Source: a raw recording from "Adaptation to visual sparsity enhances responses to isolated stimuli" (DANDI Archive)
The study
The authors image genetically targeted neurons of the motion-vision pathways in the optic lobe of living, head-fixed Drosophila viewing light and dark patterns, and ask whether and how these neurons adapt to stimulus sparsity, that is, whether contrast changes are rare and isolated or dense.

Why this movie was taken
It is one of many recordings in the collection, not chosen for what it shows, and may be uneventful. Mi1 neurons (ON-pathway medulla cells; recorded genotype +;ArcLD;R19F01) in a female aged 2-7 days express the voltage sensor ArcLight, which dims slightly on depolarisation. One two-photon plane, 930 nm excitation. Top: fluorescence, background-subtracted. Bottom: change from each pixel's median in the clip (grey none, white brighter, black dimmer), more heavily smoothed. The clip is the first minute (0-59.62 s) of 15 min; 156 frames, each averaging 5 raw frames at a stated 13 frames/s (about 0.38 s per frame; the file also carries a conflicting rate of 3), so fast voltage changes are blurred. Stimuli and their times are not recorded; nor is scale. The picture may be rotated or mirrored. Speckle is photon noise; paired black and white edges may be tissue motion, faint stripes stray stimulus light. Bleaching and motion were not further corrected.

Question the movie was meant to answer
Does the ArcLight signal of Mi1 neurons change during the visual stimulation experiment, and if so where, when and in which direction?

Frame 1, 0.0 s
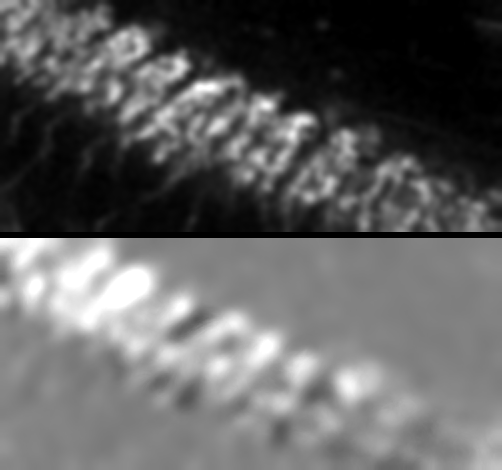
Mi1 neurons are columnar cells of the medulla, roughly one per visual column, so neighbouring arbors sample neighbouring points in the fly's view. From other work, photoreceptors drive lamina cell L1, whose glutamate inhibits Mi1 through chloride channels. Brightening silences L1 and so depolarises Mi1, which excites the direction-selective T4 cells with acetylcholine. Mi1 has arbors in layers M1, M5 and M9-10. Here the labelled membrane forms one band of repeating, looped clumps, about one per column, with thin neurites leaving only one side. This is probably the M9-10 terminal layer, with axons arriving from more distal medulla, though one plane cannot prove it.

The experiment asks whether Mi1's voltage responses to light and dark adapt to how sparse those changes are. ArcLight should dim as Mi1 depolarises.

At the start, most arbors are brighter than their own median for the minute, most strongly toward one end of the band. Taken as voltage, they would be more hyperpolarised now than later. But unbleached indicator at the start of imaging would also look brighter, and the dark patches between and beside bright columns suggest the tissue sits slightly displaced. One frame cannot separate these, so no visual response can be claimed yet.

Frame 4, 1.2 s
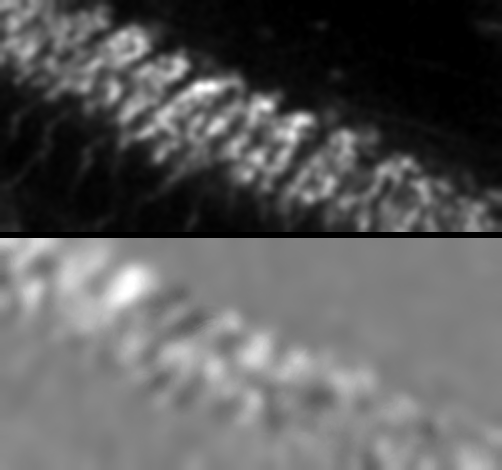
The Mi1 arbors lose ArcLight fluorescence over this first 1.2 s, the direction expected if the terminals depolarise. The fall is clearest toward the end of the band that began with the largest excess, where several columns approach their median while one arbor stays well above it. Farther along, neighbouring columns decline less evenly, and some patches flicker.

The dark gaps between columns largely keep their places as the bright excess shrinks, so the remaining tissue offset probably does not explain all of the loss. Similarly bright arbors in the middle lose less, which argues against bleaching in simple proportion to brightness, though a slight tilt or focus drift could produce that gradient.

ArcLight in other neurons responds within tens of milliseconds, so a decline lasting about a second would need sustained depolarisation, perhaps as the cells adjust to a newly lit scene. Early photobleaching or photoswitching of the indicator at scan onset fits at least as well. A later rebound would favour voltage.

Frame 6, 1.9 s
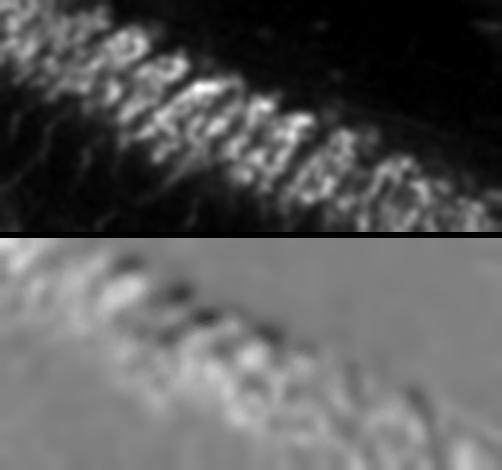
The medulla tissue shifts across the band here, and this explains the new pattern of light and dark edges on the Mi1 arbors better than voltage does. At 1.5 s the arbors were brighter than their median on the side away from the neurites and darker on the neurite side. By 1.9 s this has reversed, with dark patches lining the outer tips of several neighbouring columns and mild excess on the neurite side. A single depolarisation would dim whole terminals rather than flip opposite edges of the same columns, so the arbors have moved toward their neurites, by only about 1 to 2% of the spacing between columns. Muscle activity or haemolymph pumping commonly moves the fly brain this way, though neither is visible here.

The shift is too small to explain the broader decline. The arbor with the largest excess has been losing signal steadily since the first frame, from about 17% above its median to 9% at 1.5 s and 6% now, even after the movement is allowed for. A decline this smooth from scan onset fits early bleaching or photoswitching of ArcLight best, with slow depolarisation still possible. No visual response stands out from it.

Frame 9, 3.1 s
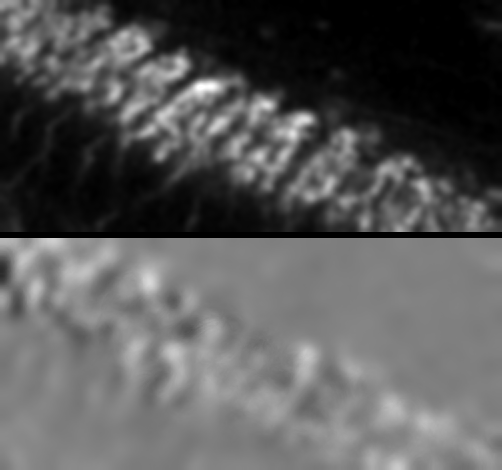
The medulla tissue recovers from its displacement toward the neurites, so the dark outer tips of the Mi1 arbors vanish within about 0.4 s, by 2.3 s. Read as voltage, that would be tips repolarising together, but the columns' outer edges simply return to place, which supports the motion reading.

The arbors do not settle exactly at their median position. By 2.7 s, and largely still at 3.1 s, bright and dark patches sit side by side within and between columns, as expected if the tissue now rests slightly displaced, partly along the band. The arbors themselves keep their shapes and look offset by a small fraction of a column.

Beneath these paired edges, the broad excess is patchier and weaker than at 1.9 s, which fits bleaching, refocusing or modest depolarisation equally well. No column dims or brightens as a whole in a way that stands apart from the movement, so a visual response remains undemonstrated. A fast, small one could be hidden by averaging and motion.

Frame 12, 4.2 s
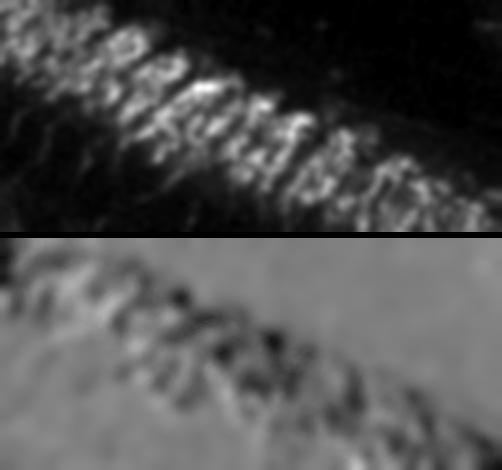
The Mi1 arbors lose about 5% of their ArcLight signal in one step between 3.8 and 4.2 s, as expected if the terminals depolarise together when light increases. Until 3.8 s the band mean had been steady for about 1.5 s, the onset decline having levelled off, while paired bright and dark patches rearranged within and between columns through small tissue shifts. By 4.2 s nearly nine tenths of the labelled band is dimmer than one frame earlier, once movement is allowed for, with the greater losses in the middle and toward the end that began with less excess.

The tissue also moves toward the neurites in this frame, by about 1 to 2% of a column spacing, and this probably adds the dark outer tips and the patches that stay bright on the neurite side. Sliding the arbors that far sideways would change the band's mean by less than 0.5%, so it cannot supply the loss. A change of depth could dim the band, and bleaching would not arrive as a step.

A shared depolarisation, as when L1 falls silent and releases Mi1 from inhibition, is therefore the best reading so far. One step without a recorded stimulus time cannot establish it; the same step returning at regular times would.

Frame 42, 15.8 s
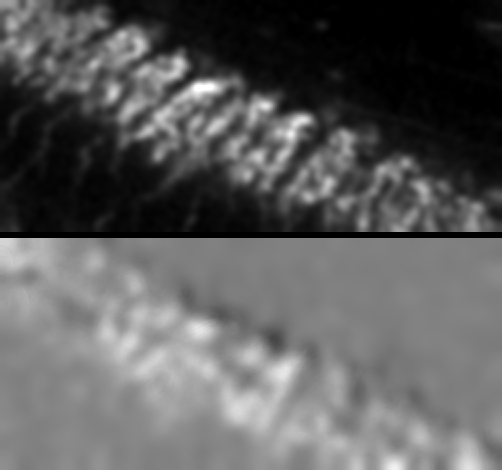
The Mi1 arbors now switch together between a dimmer and a brighter state about every 2 s, the pattern expected if the terminals depolarise and repolarise with a repeating change of light. After the step at 4.2 s they stayed dim to 5.4 s, were bright from about 6.2 to 7.7 s, lower from 8.1 to 9.6 s, bright again to 11.9 s, near the median from 12.3 to 13.8 s, and broadly bright from 14.2 s until now. The levels differ by about 3 to 5% of the signal, and most changes are completed within one or two frames.

The arbors move along and across the band throughout, and dark outer tips at 11.9, 14.2 and 15.8 s mark displacement toward the neurites. These shifts are a few hundredths of a column spacing and too small to change the band's mean by this much. The fall at 12.3 s comes while the arbors hold nearly the same displacement as at 11.9 s. Bleaching cannot produce the repeated rises.

In Mi1, light increases depolarise and light decreases hyperpolarise (PMC6079023). The dim phases are therefore probably the lighter part of the stimulus and the bright phases the darker part, although no stimulus record confirms it. The arbors' shape and arrangement are unchanged.

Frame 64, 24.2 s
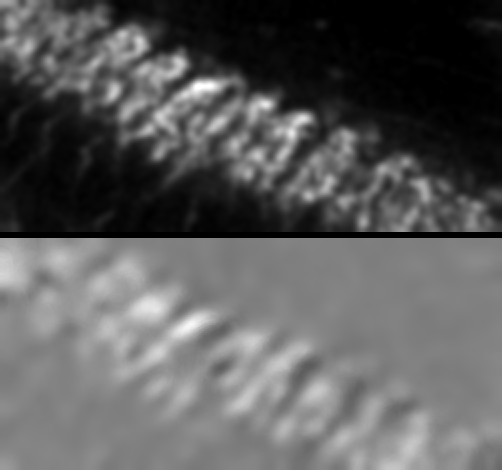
The Mi1 terminals keep alternating between their two levels, which strengthens the reading of a response locked to a repeating stimulus. ArcLight falls across the band at 16.2 to 16.5 s, rises at 18.5 s, falls at 20.4 s and rises again at 22.3 s, so that successive falls, like successive rises, are about 4 s apart. At 24.2 s the arbors are near the end of a bright phase, the hyperpolarised direction, at nearly the same level as at 15.8 s and 20.0 s. The size of the change, about 3%, is close to that of the preceding cycles.

The resting position of the tissue has also changed. The dark outer tips of 15.8 s have given way to alternating bright and dark stripes along the flanks of successive columns, as expected if the medulla lies slightly shifted along the row of columns. The same stripes appeared at 20.0 s. They ride on top of the voltage-like change and do not cause it: at 18.5 s and at 20.4 to 20.8 s the whole band changes level whether the tissue is nearly still or moving, and sideways movement should balance gain against loss within each column.

With no lasting fall in the bright level over these 8 s, bleaching has little influence here.

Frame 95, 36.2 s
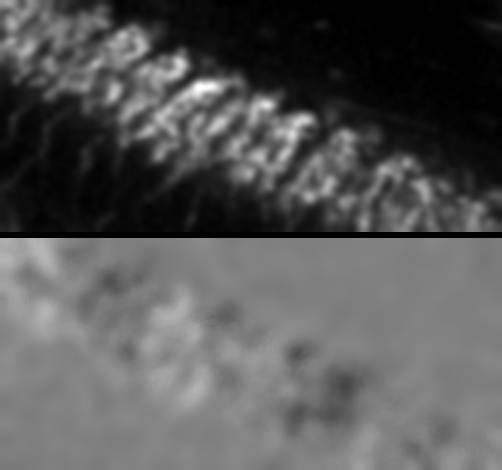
The Mi1 arbors go through three more cycles of dimming and brightening, the direction of depolarisation and then repolarisation, while their overall ArcLight level sinks by about 3 to 4%. The signal steps down at 24.6, 28.8 and 32.7 s and up at 26.5, 30.8 and 34.6 s, still about 4 s from fall to fall. Many columns dip together from 32.7 to 34.2 s, and the bright phase that follows ends about now. The tissue jolt toward the neurites at 32.3 s adds paired edges at the start of that dip, but the dimming lasts well after the arbors are back in place by 33.5 s.

The broad excess of 24.2 s has gone because the whole cycle, bright and dim phases alike, now runs lower. Slow bleaching or focal drift could do this, as could a lasting depolarisation; the cycle itself is not weaker.

The tissue lies close to its median position from 34.6 s, which exposes differences between columns. At 35.0 s a few middle columns are bright beside a dimmer group, and at 36.2 s the columns just farther along are dim while the middle ones stay bright. Groups of columns probably change level at slightly different times, as neighbouring columns view different points of the scene, though noise and uneven deformation contribute in any single frame.

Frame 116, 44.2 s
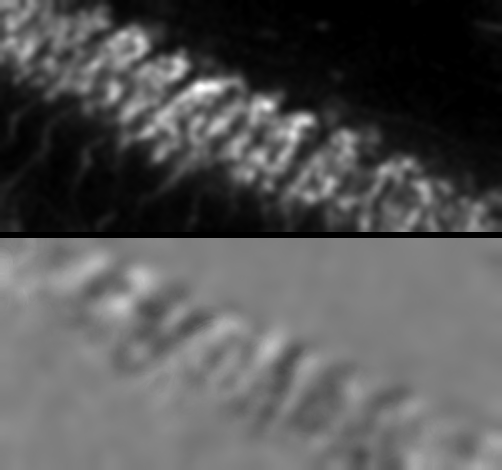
The Mi1 arbors complete two more cycles, depolarised in direction from 36.5 to 38.5 s and from 40.8 to 42.3 s and repolarised from 38.8 to 40.4 s and from 42.7 s until now. At 40.4 s they sat slightly above their median; by 40.8 s more than nine tenths of the band had dimmed by a median of over 5%; and by 42.7 s most of that had been regained. The swing remains about 4%, so nothing yet suggests that the response weakens with repetition.

At 37.7 s the tissue makes its largest excursion of the recording so far, about 4% of a column spacing toward the neurites, drawing strong dark outer tips beside bright patches. It relaxes within one frame, yet the arbors were already dim at 36.9 s and remain dim to 38.5 s. The lurch therefore lies within a dim phase without starting or ending it. A smaller lurch at 41.9 s does the same, and the bright rim at 42.3 s marks the rebound away from the neurites.

At 42.3 s the middle columns are still deeply dim, but those just farther along have begun to recover, so the terminals do not all repolarise at once. By 44.2 s the medulla again shows the striped flanks of a small shift along the row.

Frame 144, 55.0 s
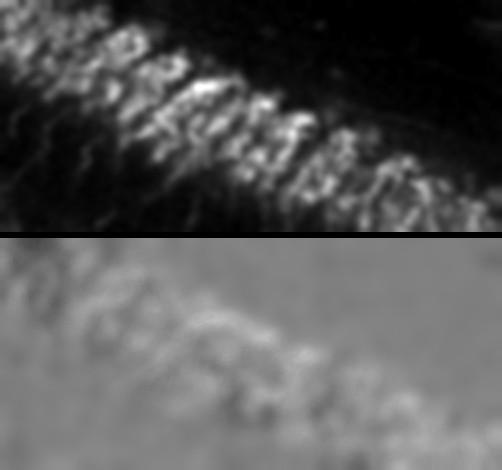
The Mi1 arbors dim for about 2 s three more times, the direction of depolarisation, and at 55.0 s they have just stepped back to slightly above their median. They are dim from about 44.6 to 46.5 s, 48.8 to 50.4 s and 53.1 to 54.6 s, and near or modestly above median between. The timing matches the earlier cycles and the swing of about 4% is undiminished, as expected of terminals following a repeated light change and with no sign of their adapting to it.

At 53.9 s strong dark outer tips beside bright patches mark a lurch toward the neurites, probably muscle-driven and smaller than the one at 37.7 s. It comes about 0.8 s after the arbors dimmed, so it cannot have caused the fall. The arbors are back near their median position by 54.2 s but stay dim for two more frames, then brighten across nearly the whole band without moving.

At 54.6 s the dim middle columns end abruptly beside a brighter group, as at 30.4, 42.3 and 50.4 s, each late in a dim phase. This repeated order suggests that those neighbouring columns repolarise earlier, perhaps because they view a part of the scene that darkens sooner. The arbors keep their arrangement.

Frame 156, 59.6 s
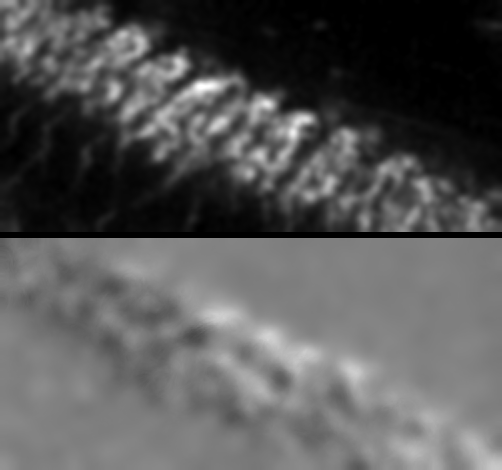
The Mi1 terminals run one more cycle: ArcLight stays near or slightly above median to 56.5 s, steps down by 4 to 5% at 56.9 s, the direction of depolarisation, and is back by 59.2 s. The medulla lurches toward the neurites at 57.3 s, drawing dark outer tips beside bright patches, but the arbors had already dimmed one frame earlier. The lurch thus falls within the dim phase, as it did around 54 s, and does not start it. The fly may tend to move when the scene brightens, though a few events cannot show that.

By 58.1 s the middle columns are broadly dim while those just farther along are nearer to recovery, the same order as in earlier cycles. The bright outer rim that remains at 59.6 s shows the arbors resting slightly away from the neurites, by about 1% of a column spacing, while the band's mean signal has returned.

Across this minute ArcLight alternates between two levels with a regular period of about 4 s, with small tissue movements laid over it. This is best explained by Mi1 following a repeated light change: depolarised in the dim half, hyperpolarised in the bright half. Faster components would be lost in the averaging.

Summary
Mi1 neurons carry brightening signals through the medulla. Light silences L1, relieving its glutamatergic inhibition, with GABA also contributing (PMC6845231), and depolarises Mi1, which excites T4 with acetylcholine (PMC8891015). Depolarisation should dim ArcLight. Here a row of looped, roughly column-wise arbors, probably the M9-10 terminals, keeps its arrangement throughout.

The arbors start about 7% above their median, most strongly at one end of the band, and settle by about 2.3 s, probably through bleaching or photoswitching of the indicator. From 4.2 s they alternate between a dimmer and a brighter level, each lasting about 2 s, for 14 cycles to the end. The period is 4.07 s at the stated frame rate and the swing about 4%. Both levels sink by roughly 4% over the first 30 s and then hold, as slow bleaching or focal drift would produce. Small tissue movements, up to about 4% of a column spacing at 37.7 s, add paired edges and rims.

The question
Yes. The ArcLight signal of Mi1 changes repeatedly, and the change is very probably a visual response. It falls, the direction of depolarisation, at about 4.2, 8.1, 12.3, 16.5, 20.4, 24.6, 28.8, 32.7, 36.9, 40.8, 45.0, 48.8, 53.1 and 56.9 s, and rises about 2 s after each. Essentially the whole band takes part, most strongly in the middle columns and at the end that began with less excess. The fine neurites dim too.

Movement does not explain it. The alternation accounts for about 71% of the variance in the band's mean, against 16% for measured displacement; it persists when the tissue lies still; and fine detail is equally sharp in both states. The loss is nearly proportional to local brightness, unlike added stray light. Three other ArcLight-labelled flies show the same period and closely similar timing from the start of recording, one of them less strongly, which a fly's own movements could not produce; a fourth shows none. Light phases probably coincide with the dim halves, but the stimulus and its times are not recorded, so this is inferred from the known response of Mi1. The swing does not shrink over the minute. That shows no adaptation to this repetition, but does not test sparse against dense stimuli. Averaging hides faster components.

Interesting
First, columns do not all follow the cycle at the same time. A group just beyond the middle recovers late in the dim half while its neighbours are still dim, and tends to be relatively dim late in the bright half. The pattern returns with the same 4.07 s period after displacement is allowed for. It could reflect a stimulus that reaches parts of the field at different times, or columns with different adaptation. I am confident it recurs, but not of its cause. Receptive-field mapping aligned to stimulus records would decide.

Second, several of the clearest lurches after 30 s, at 37.7, 41.9, 49.6, 53.9 and 57.3 s, fall within dim halves and after the dimming has begun. The fly may be moving in response to light, or this may be chance. Confidence is low; filming the legs and proboscis over the full 15 min would test it.

Third, the size of the swing varies severalfold along the band, from about 2% to more than 6%. Columns viewing parts of the scene away from the display could respond less, or some terminals could lie partly out of plane. I am confident of the difference, not its cause. Mapping receptive fields and imaging several depths would separate these.

